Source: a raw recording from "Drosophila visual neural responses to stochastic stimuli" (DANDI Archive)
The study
The authors image neurons of the motion-detection circuit in the optic lobe of living Drosophila viewing visual stimuli. They alter ion channel expression in single cell types to ask whether and how the timing of inputs to the direction-selective T4 and T5 cells affects speed tuning.

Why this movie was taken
It is one of many recordings made to measure the response dynamics of individual cell types, in control and manipulated flies. This is a female control fly with no manipulation listed. Axons of Mi1 neurons, excitatory medulla inputs to T4, carry GCaMP6f (brighter when calcium rises). One grey fluorescence panel; scale not recorded. The clip runs from 0 to 59.69 s: 195 frames, each averaging 4 raw frames (1891-2670 of 10053), about 0.31 s apart if the stated 13 Hz is right (the series header says 3 Hz, taken as an error). Averaging hides faster changes. Stimulus content and times are not stored. Stored frames appear motion-corrected, leaving black margins and jumps; 253 raw frames were moved back, with lost parts black. Smoothing is 1 px and contrast is fixed; bleaching is uncorrected. Stripes or uniform flicker are probably stray stimulus light. The clip was not chosen for its content and may be uneventful.

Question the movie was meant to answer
Does calcium fluorescence in control Mi1 axons change over time during a visual stimulus session, and if so, where and how fast?

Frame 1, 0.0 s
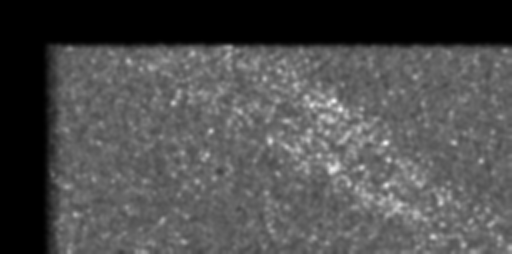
Mi1 neurons repeat once per column across the fly's medulla, so each one reports brightness at roughly one point in visual space. In other work, light hyperpolarizes photoreceptor-driven L1 cells, and Mi1, their main partner, depolarizes, its calcium rising. Falling glutamate release from L1, relayed by the glutamate-gated chloride channel GluClalpha, was long the simple explanation, but Mi1 still responds when that channel is removed from it alone, and GABA receptors also take part (PMC6845231). Mi1's axon terminal in medulla layers M9 and M10 then excites T4 dendrites, probably with acetylcholine (PMC5435463). T4 compares this signal with slower or differently timed inputs from neighbouring columns to extract motion direction, so the kinetics of Mi1 help set the speed T4 prefers. The study changes ion channels to shift that timing; this unmanipulated fly supplies the normal baseline.

GCaMP6f in the Mi1 axons marks an oblique, grainy band, probably the layer where terminals of many neighbouring columns line up side by side. Within the band, signal is concentrated along two edges with a dimmer strip between, which may reflect arbor sublayers, though individual columns cannot be separated here. The axons are dim, only modestly above background, and isolated specks outside the band are mostly detector noise. Low resting calcium would fit, but so would modest expression, and one frame cannot tell whether any axon is responding. Later frames must rise within the band itself to count as activity.

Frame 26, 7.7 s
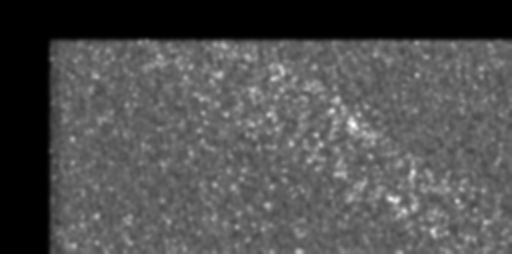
The Mi1 axons probably go through about 2.5 s of calcium entry followed by quick clearance, the first change in this clip large enough to suggest activity. The terminal band fades until about 2.5 s, brightens briefly at 3.4 s, mainly in its upper half, then rises steeply to a first peak at 4.3 s. It stays raised, with dips, until 6.5 s and loses most of the extra signal by 6.8 s. Both edges rise and fall together, as expected if they are sublayers of the same arbors, and tissue beyond the outer edge does not change, which argues against stray stimulus light.

The upper-middle stretch roughly quadruples its signal above background, while the lower stretch stays near rest until a small increase at 6.2 to 6.5 s, so columns viewing different points probably received different input. An elevation this long outlasts GCaMP6f's decay, so calcium probably kept entering; in other work Mi1 calcium peaks at light onset and then holds a plateau until light offset (PMC13211874). A fall within about 0.3 s is near GCaMP6f's limit, and misaligned exposures at 6.8 s may exaggerate it, but the signal stays low afterwards. Most jumps of the field move border and tissue together, so they come from image alignment rather than brain movement. A depth shift cannot be excluded, and without stimulus times the cause stays open.

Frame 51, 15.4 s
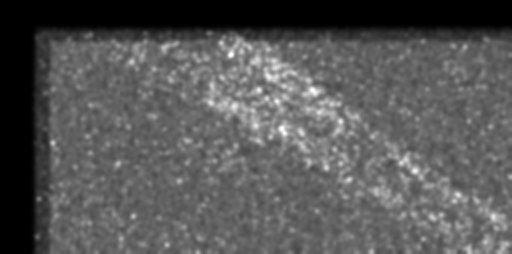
The Mi1 axons probably go through a second, much stronger round of calcium entry, confined largely to the columns of the upper and middle stretches. After a small, brief rise along the whole terminal band at 8.0 to 8.3 s, the axons return to rest, lowest near 11 s. Signal then recovers from 11.4 s and jumps between 12.0 and 12.3 s, peaking at 12.6 s along both edges and the strip between. The jump takes about 0.3 s between frames aligned almost alike, which fits rapid depolarization opening voltage-gated calcium channels.

The upper-middle axons decline only gradually, still bright at 14.2 s and at about half their peak from 14.5 to 15.4 s. Such a slow decline outlasts GCaMP6f's usual decay, so calcium was probably still entering, as in a plateau response. The lower stretch stays near rest through all of this, while its own texture remains recognizable. Columns viewing different points therefore probably received different input; tissue going out of focus would have blurred that stretch. No order of spread along the band is established, because stretches that seem to join late partly reflect alignment shifts along the band's length. Tissue beyond the outer edge changes little, which argues against stray light, but no stimulus record confirms a visual response.

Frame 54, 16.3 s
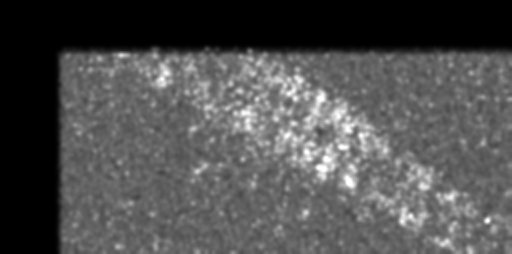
The Mi1 axons probably take in calcium again before the second wave has fully cleared. The terminal band holds steady from 15.4 to 15.7 s, brightens clearly by 16.0 s, and at 16.3 s its middle is brighter still along both edges, with the lower stretch now joining in discrete patches. The frames at 15.7 and 16.0 s are aligned almost alike, so the first step is probably real calcium entry. GCaMP6f can report a rise this quickly, so depolarization opening voltage-gated channels in many columns at once is plausible. Unlike the earlier rise, this one recruits the lower columns as well, which could mean a broader stimulus. Tissue beyond the outer edge does not brighten with it.

The signal now gathers into coarse clumps, possibly individual terminals or small groups of them, which would fit Mi1's one-cell-per-column layout, although no regular spacing is clear in this frame. Better alignment within these averaged frames could also sharpen them.

Alignment shifts the field mostly along the band's own length here, so a given stretch need not contain the same columns from frame to frame unless that shift is taken into account; the rise remains when it is.

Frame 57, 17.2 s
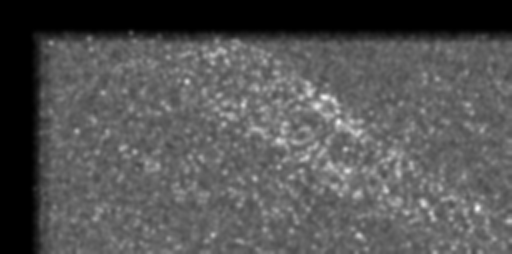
The Mi1 axons probably stop taking in calcium and clear it, ending the brief third rise. Most of the fall comes between 16.3 and 16.6 s, along both edges of the terminal band and in its lower stretch, with a smaller drop by 16.9 s. This fits calcium channels closing as the axons repolarize, followed by pumping and buffering, with GCaMP6f's unbinding slowing the visible decay. The signal above rest falls by roughly two thirds in about 0.3 s, near the fast end for GCaMP6f, whose unbinding rates are a few per second (PMC5138832). The two frames are each well aligned and aligned almost alike, so sideways movement or blurred averaging does not explain the loss; a depth shift remains possible.

The outer edge in the middle of the band keeps the most signal at 17.2 s, through residual calcium or denser indicator. Elsewhere the axons are close to their resting level. The clumps I suggested might be individual terminals become hard to follow as they dim, so this interval cannot test that reading.

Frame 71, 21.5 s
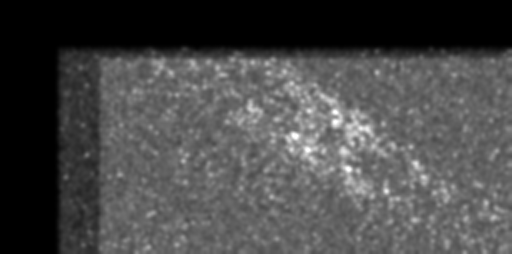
The Mi1 axons probably go through another strong round of calcium entry after about three seconds near rest. The terminal band is faint at 17.8 to 18.2 s, recovers modestly at 18.5 to 19.1 s, lower stretch included, and reaches a low at 19.7 s. Signal then builds through 20.3 and 20.6 s and peaks at 20.9 s, bright along both edges over most of its visible length. The rise takes about 1.2 s and is steepest in its last 0.3 s, between frames aligned almost alike. Depolarization opening calcium channels across many columns would fit, and tissue beyond the outer edge does not brighten.

The columns then part ways. By 21.5 s the lower stretch is back near rest while the middle stays bright, so calcium probably clears early where a brief input ended and keeps entering where input persists. The gaps between strong rises are uneven, compatible with an irregular stimulus. At 19.4 s the inner edge slightly outshines the outer, the reverse of 17.2 s, but only in weak signal; during the strong rise both edges climb together, so independent control of the two sublayers is not shown.

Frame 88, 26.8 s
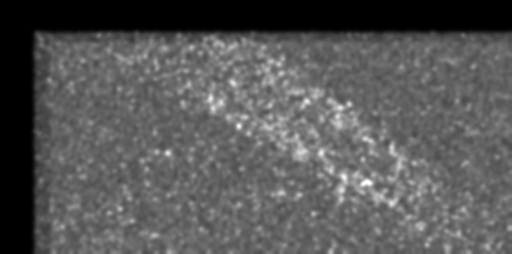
The Mi1 axons probably hold raised calcium in the middle columns for several seconds, then take in calcium across the whole band in one brief event, the broadest so far. The middle of the terminal band stays bright from 21.5 s to about 25.2 s, with the upper stretch joining at 23.4 s and again at 25.2 to 25.5 s, while the lower stretch stays near rest. Such a plateau far outlasts GCaMP6f's decay, so calcium either entered continuously or in brief entries too close to separate. In other work Mi1 calcium holds a plateau while light persists (PMC13211874). By 25.8 s the middle has faded.

At 26.2 s every stretch brightens at once along both edges, and the band's signal above background about doubles. The frames at 25.8 and 26.2 s are each sharp and aligned alike, and tissue beyond the outer edge does not change, so this is strong evidence for calcium entry in many columns together. Thin processes meeting the band from its inner side brighten too; they are probably Mi1 axon shafts descending to their terminals, sharing the same depolarization. The signal falls by 26.5 s and is moderate by 26.8 s. A full-field brightening could drive such an event, but no stimulus record shows one.

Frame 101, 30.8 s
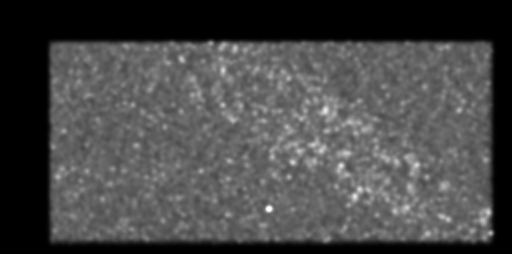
The Mi1 axons probably go through a series of brief calcium rises across many columns, without the long plateau seen before. The terminal band brightens sharply between 27.4 and 27.7 s along both edges, lower stretch included, and fades through 28.0 s to a low by 28.3 s. It brightens again, less strongly, at 29.2 s, reaches a minimum at 29.8 s, recovers slightly at 30.2 s, mostly along the edges, and is weak at 30.5 to 30.8 s. The first two rises each appear within about 0.3 s between frames aligned alike, and tissue beyond the outer edge does not brighten with them. Brief depolarization of many columns followed by calcium clearance would fit, and the shrinking peaks could reflect weakening input or adaptation.

A short strand crosses the lower stretch between the two edges at 26.8 s and recurs from 28.0 to 30.8 s. It is probably an Mi1 process linking arbor sublayers, and its persistence shows that broadly the same columns stay in view, so sliding along the layer is not the cause of these changes. Depth shifts remain possible. A bright clump often sits at the strand's inner end, which favours dense labelling there over a late-responding column.

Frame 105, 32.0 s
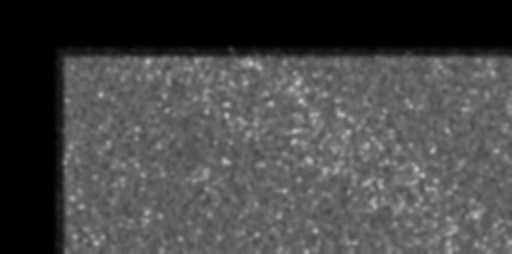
The Mi1 axons probably stay close to rest here and then fall to one of their lowest calcium levels so far. From 30.8 to 31.7 s the terminal band as a whole barely changes; only the outer edge in its middle strengthens a little by 31.4 s, with a few bright spots elsewhere, and this is gone by 31.7 s. If that is calcium entry, it is small and restricted to a few terminals, nothing like the rises at 26.2 or 27.7 s.

By 32.0 s both edges and every stretch are uniformly faint. Calcium extrusion after the preceding brief rises, with channels closed in nearly all columns, would fit. The evenness of the low argues that no column is being strongly driven, and it resembles the quiet periods near 11 and 29.8 s. Tissue beyond the outer edge stays nearly constant. Exposures at 31.7 s are misaligned, so the fall cannot be timed closely, and a depth shift could deepen it. The crossing strand is hard to see here, as expected when the axons carrying it are dim.

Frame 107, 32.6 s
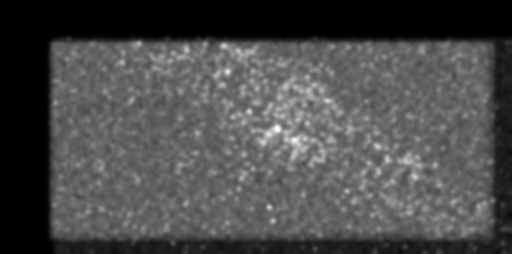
The Mi1 axons probably begin a new round of calcium entry from rest, confined to the upper half of the band. After the low at 32.0 s, the upper-middle stretch of the terminal band brightens modestly by 32.3 s and strongly by 32.6 s, while the middle gains little and the lower stretch does not rise at all. The second step is the better evidence for calcium entry, because the frames at 32.3 and 32.6 s are aligned almost alike and tissue beyond the outer edge does not brighten. GCaMP6f can rise within about 0.3 s, so fresh depolarization of those columns is plausible, and the silence of their neighbours suggests a local input, such as a bright patch falling on one part of visual space.

Both edges of the upper-middle stretch rise, the inner one more at 32.6 s. That could mean stronger entry in one arbor sublayer, a difference in labelling or a small depth shift, and one frame cannot choose between them.

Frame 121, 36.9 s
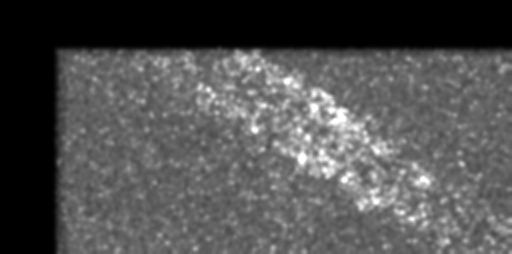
The Mi1 axons of the upper columns probably hold raised calcium for more than three seconds, and then many columns take in calcium at once, one of the strongest and broadest rises so far. From 32.9 to 36.3 s the upper-middle stretch of the terminal band stays bright along both edges, with shallow dips near 33.5 and 35.1 s and a strengthening at 36.0 s. The lower stretch remains at rest until about 36.3 s. Its texture stays sharp meanwhile, so loss of focus is an unlikely reason for its silence. Continued depolarization of a local group of columns would fit, as expected if one part of visual space stays bright.

Between 36.3 and 36.6 s the middle and lower stretches brighten sharply, and at 36.9 s both edges, the strip between and the lower stretch are all bright. The frames at 36.3 and 36.6 s are both sharp and aligned alike, which makes this step good evidence for calcium entry across columns. Tissue on both sides of the band brightens briefly at 36.3 s, probably stray light, but it is back to normal when the axons brighten. Because both edges are bright by 32.9 s, the stronger inner edge at 32.6 s is weak evidence for a sublayer difference.

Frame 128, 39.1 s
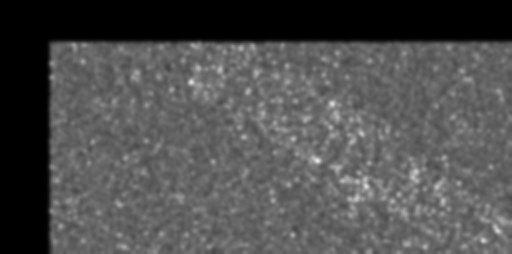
The Mi1 axons probably reach peak calcium around 37.2 s, then clear it over nearly two seconds, a slower and steadier decline than the abrupt falls before. The middle of the terminal band is brightest at 37.2 s even though that frame blends misaligned exposures, which supports real calcium entry in the preceding rise. Signal then falls through 37.5, 38.2 and 38.5 s to a faint haze by 39.1 s, while tissue beside the band stays nearly constant. Channel closure followed by calcium extrusion would fit, perhaps with some entry continuing, because GCaMP6f alone usually decays faster.

Clearance is uneven: the upper stretch dims first, by 37.5 s, while both edges in the middle stay bright; a clump on the outer edge lingers at 38.5 s, and by 39.1 s the lower stretch keeps the clearest patches. Columns may therefore repolarize at different times, although a gradual tilt or depth drift could produce the same order.

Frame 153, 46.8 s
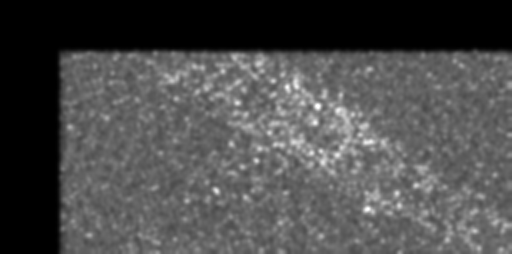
The Mi1 axons of the upper columns probably hold raised calcium for about four seconds while lower columns rest, and then a sudden, broad entry sweeps in nearly the whole band. After a small rise at 40.3 s that fades by 41.2 s, the upper and upper-middle stretches of the terminal band brighten from 41.5 s and peak at 43.1 s, when the middle joins. By 43.7 s the middle is back near rest, but the upper columns stay bright through 45.8 s along both edges, apart from a dip at 45.2 s. The lower stretch changes little, though its texture stays recognizable, so different input to different columns explains this better than loss of focus.

Between 45.8 and 46.2 s the signal above background doubles: the middle rises about fourfold and the lower stretch about doubles, while the upper columns climb further. These frames are aligned alike and tissue beyond the outer edge changes little, so fresh calcium entry in many columns is likely. The signal is lower by 46.5 s and moderate by 46.8 s. This is the same pairing as after 32.6 s, a sustained local elevation followed by a brief, broad event, which could reflect a local brightening giving way to a wider one.

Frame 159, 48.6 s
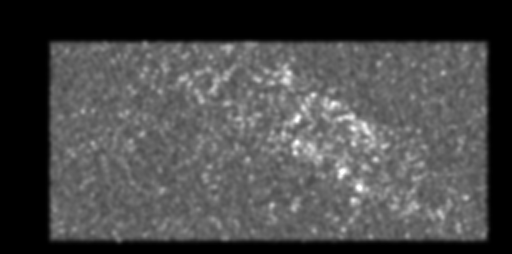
The Mi1 axons probably go on clearing the calcium of the broad event for about another second, and then a few middle columns take it in again. The terminal band is no brighter at 47.1 s than at 46.8 s, dims slightly by 47.4 s, though the lower stretch holds a little extra signal, and falls through 47.7 s to a faint trace at 48.0 s. The frames at 47.4 and 48.0 s are each well aligned, so blurred averaging does not explain the loss; repolarization followed by calcium extrusion would fit, at a pace plausible for GCaMP6f, though a depth shift could contribute.

By 48.6 s bright clumps mark both edges in the middle, while the lower stretch stays at rest and tissue beyond the outer edge changes little. Local calcium entry in those columns is plausible. The brain does seem to shift sideways around 48.0 to 48.3 s, because tissue and field border part company there, so newly focused terminals remain an alternative for this step.

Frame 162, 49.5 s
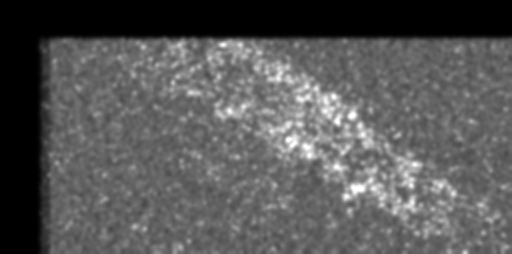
The Mi1 axons probably take in calcium across many columns at once by 49.5 s, in one of the broadest rises of the clip. The terminal band is only moderately bright at 48.9 and 49.2 s, then both edges, much of the strip between and the lower stretch brighten together within about 0.3 s. GCaMP6f can rise that fast, so widespread depolarization opening voltage-gated channels would fit. The brain is registered nearly alike at 49.2 and 49.5 s and tissue beside the band does not brighten, which supports calcium entry over sideways movement or stray light, though a depth shift remains possible.

Whether this continues the rise at 48.6 s is unclear. The softer signal at 48.9 s comes from blended, misaligned exposures, so it cannot show that calcium cleared in between. The near-simultaneous rise gives no sign of a signal spreading column by column, although a sweep faster than this sampling would be hidden.

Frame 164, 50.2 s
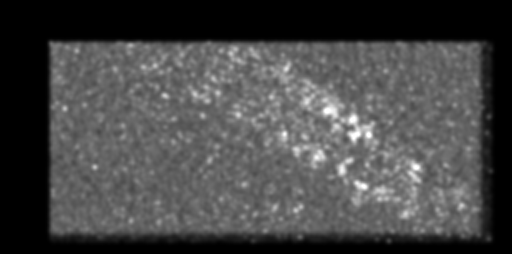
The Mi1 axons probably clear more than half of the extra calcium from the broad rise within about 0.6 s, though unevenly. Most of the loss is already present at 49.8 s, and by 50.2 s the upper and upper-middle stretches of the terminal band, the strip between the edges and much of the lower stretch have dimmed. The outer edge in the middle stays nearly as bright as before, in compact clumps. Repolarization closing calcium channels in many columns, with entry continuing in a few, would fit, and GCaMP6f can decay at this pace. Tissue beyond the outer edge stays nearly constant.

The surviving clumps could instead be densely labelled terminals, made conspicuous by the good alignment of the frame at 50.2 s. The frame at 49.8 s blends misaligned exposures, so its softer signal cannot time the fall exactly. A depth shift could also dim one stretch and sharpen another. Brightness alone does not show that the same terminals stayed active throughout.

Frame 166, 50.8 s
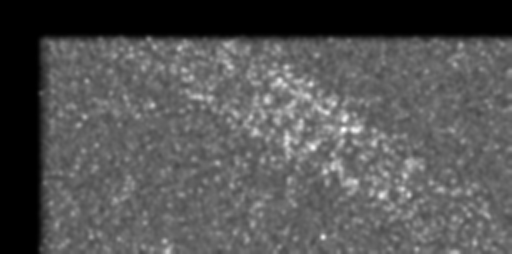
The Mi1 axons of the middle columns probably go on clearing calcium, while calcium persists or re-enters modestly farther up the band. The compact clumps of the middle and lower stretches soften by 50.5 s. By 50.8 s weaker patches lie in similar places along the inner edge and on the outer edge of the lower stretch. That rough match suggests some of the same terminals remain in view, so their dimming over about 0.6 s would fit calcium extrusion and GCaMP6f's decay.

The upper-middle stretch behaves oppositely: by 50.8 s it regains some signal, including its outer edge and fine texture in the strip between, while tissue beyond the outer edge changes little. Weak depolarization of those columns is possible. The band's total signal hardly changes over this interval, however, so the shift between stretches is small, and a slight change of depth could produce part of it. Redistribution of calcium is therefore less certain than the clumps' dimming.

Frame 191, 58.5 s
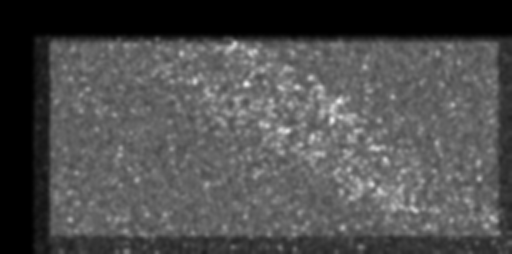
The Mi1 axons probably go through two more rounds of calcium entry in the upper half of the band, a moderate one and then a stronger one. The terminal band is faint near 51.4 s, so the modest signal between its edges at 50.8 s did not grow directly into either. The upper and middle stretches brighten at 52.6 to 53.2 s, the outer edge most, and fade by 53.8 to 54.2 s. By 54.8 s both edges of the upper-middle stretch are bright, and apart from a dip at 55.1 s they remain so through 56.0 s, then weaken markedly by 56.3 s. Tissue beyond the outer edge changes little. Over a second of sustained or repeated depolarization followed by calcium extrusion would fit.

The lower stretch gains little during either round and is slightly brighter at 57.2 to 57.5 s, after the upper-middle has faded, so columns may differ in timing, though a tilt could shift focus. Signal is low again by 58.5 s. Blended exposures soften 57.2 and 58.5 s, but the main fall precedes them, so blending does not explain it. Such a strong rise this late suggests neither bleaching nor adaptation has abolished the axons' calcium signals.

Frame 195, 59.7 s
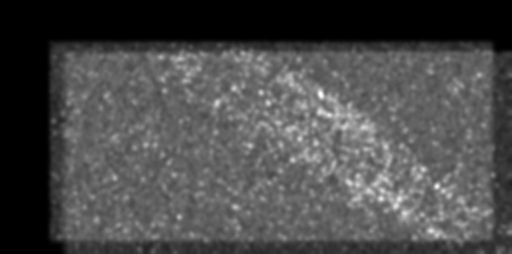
The Mi1 axons probably begin one more round of calcium entry as the clip ends. The terminal band wavers from 58.5 s to a low at 59.1 s. By 59.4 s compact clumps brighten on both edges of the lower stretch while the upper stretch stays weak, and by 59.7 s the outer edge is brighter through the upper-middle too. Depolarization opening calcium channels in more columns would fit, and tissue beyond the outer edge barely changes. The clumps at 59.4 s are partly sharpened by good alignment, but 59.7 s blends misaligned exposures and still shows the broader signal, so alignment does not explain that step. A depth shift still could.

Over the whole minute, fluorescence in these control axons repeatedly rises within about 0.3 to 2 s and falls over roughly 0.3 to 2 s, at uneven intervals. Some elevations last one to four seconds in one stretch while the lower stretch stays near rest; others are brief and involve nearly the whole band, most clearly at 26.2, 46.2 and 49.5 s. The resting level does not decline. Without stimulus times, these rises cannot be assigned to vision, nor a column order established.

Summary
Mi1 neurons, one per medulla column, carry brightness-increase signals from the lamina pathway to T4. In other work, light hyperpolarizes L1 and Mi1 depolarizes, through glutamatergic and GABAergic inhibition acting at several synapses (PMC6845231); calcium enters Mi1's terminals in layers M9/M10 and acetylcholine probably excites T4 (PMC5435463). The timing of this signal helps set T4's preferred speed.

Here, GCaMP6f in the Mi1 axons marks a band with two edges, and averaging the aligned frames resolves clumps at fairly regular spacing, strands crossing between the edges and thin shafts entering from the inner side, as expected of columnar terminals. Two kinds of rise recur. Sustained local ones fill the upper-middle or middle columns at about 4.0-6.5, 12.3-14.2, 20.9-25.2, 32.9-36.3, 41.5-45.8 and 54.8-56.0 s. Brief ones recruit nearly the whole band at 16.0-16.3, 20.9, 26.2, 27.7, 29.2, 36.6-37.2, 46.2 and 49.5 s. The axons return to rest between them, notably near 11, 19.7, 29.8, 32.0, 38.8 and 48.0 s. These rises probably reflect depolarization opening calcium channels, followed by extrusion and buffering. A depth shift could modify some of them.

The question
Partly answered. Fluorescence in these control Mi1 axons changes over time, mainly within the terminal band; the axon shafts follow weakly, while tissue beyond the outer edge stays nearly constant. Rises take about 0.3-2 s and falls about 0.3-2 s, at uneven intervals. The best evidence is the doubling from 25.8 to 26.2 s and from 45.8 to 46.2 s, each between frames aligned alike. Most jumps of the field move border and tissue together, so they come from image alignment, not brain movement. Stretches of the band differ in timing, but in no consistent order. Averaging hides faster kinetics, and without stimulus times the changes cannot be assigned to vision or used to measure response delay.

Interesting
1. Upper columns stay active for about 3-4 s (32.9-36.3, 41.5-45.8 s) while the lower stretch stays near rest and keeps its sharp texture. A local, lasting input is likelier than focus loss; confidence is moderate. In other work Mi1 holds a plateau while light persists (PMC13211874). Logged stimuli, mapped receptive fields and volumetric imaging would decide.

2. Brief events engage nearly all columns at once, and at 26.2 s the axon shafts brighten too. A full-field brightening or a shared modulatory input could do this; confidence in the event is high, in its cause low. A grey-screen control and a voltage indicator would help.

3. The two edges rise and fall together in each stretch, and strands join them, so they are probably sublayers of the same arbors without independent calcium control; confidence is moderate. Single-cell labelling and a calcium-insensitive red reference would test this.

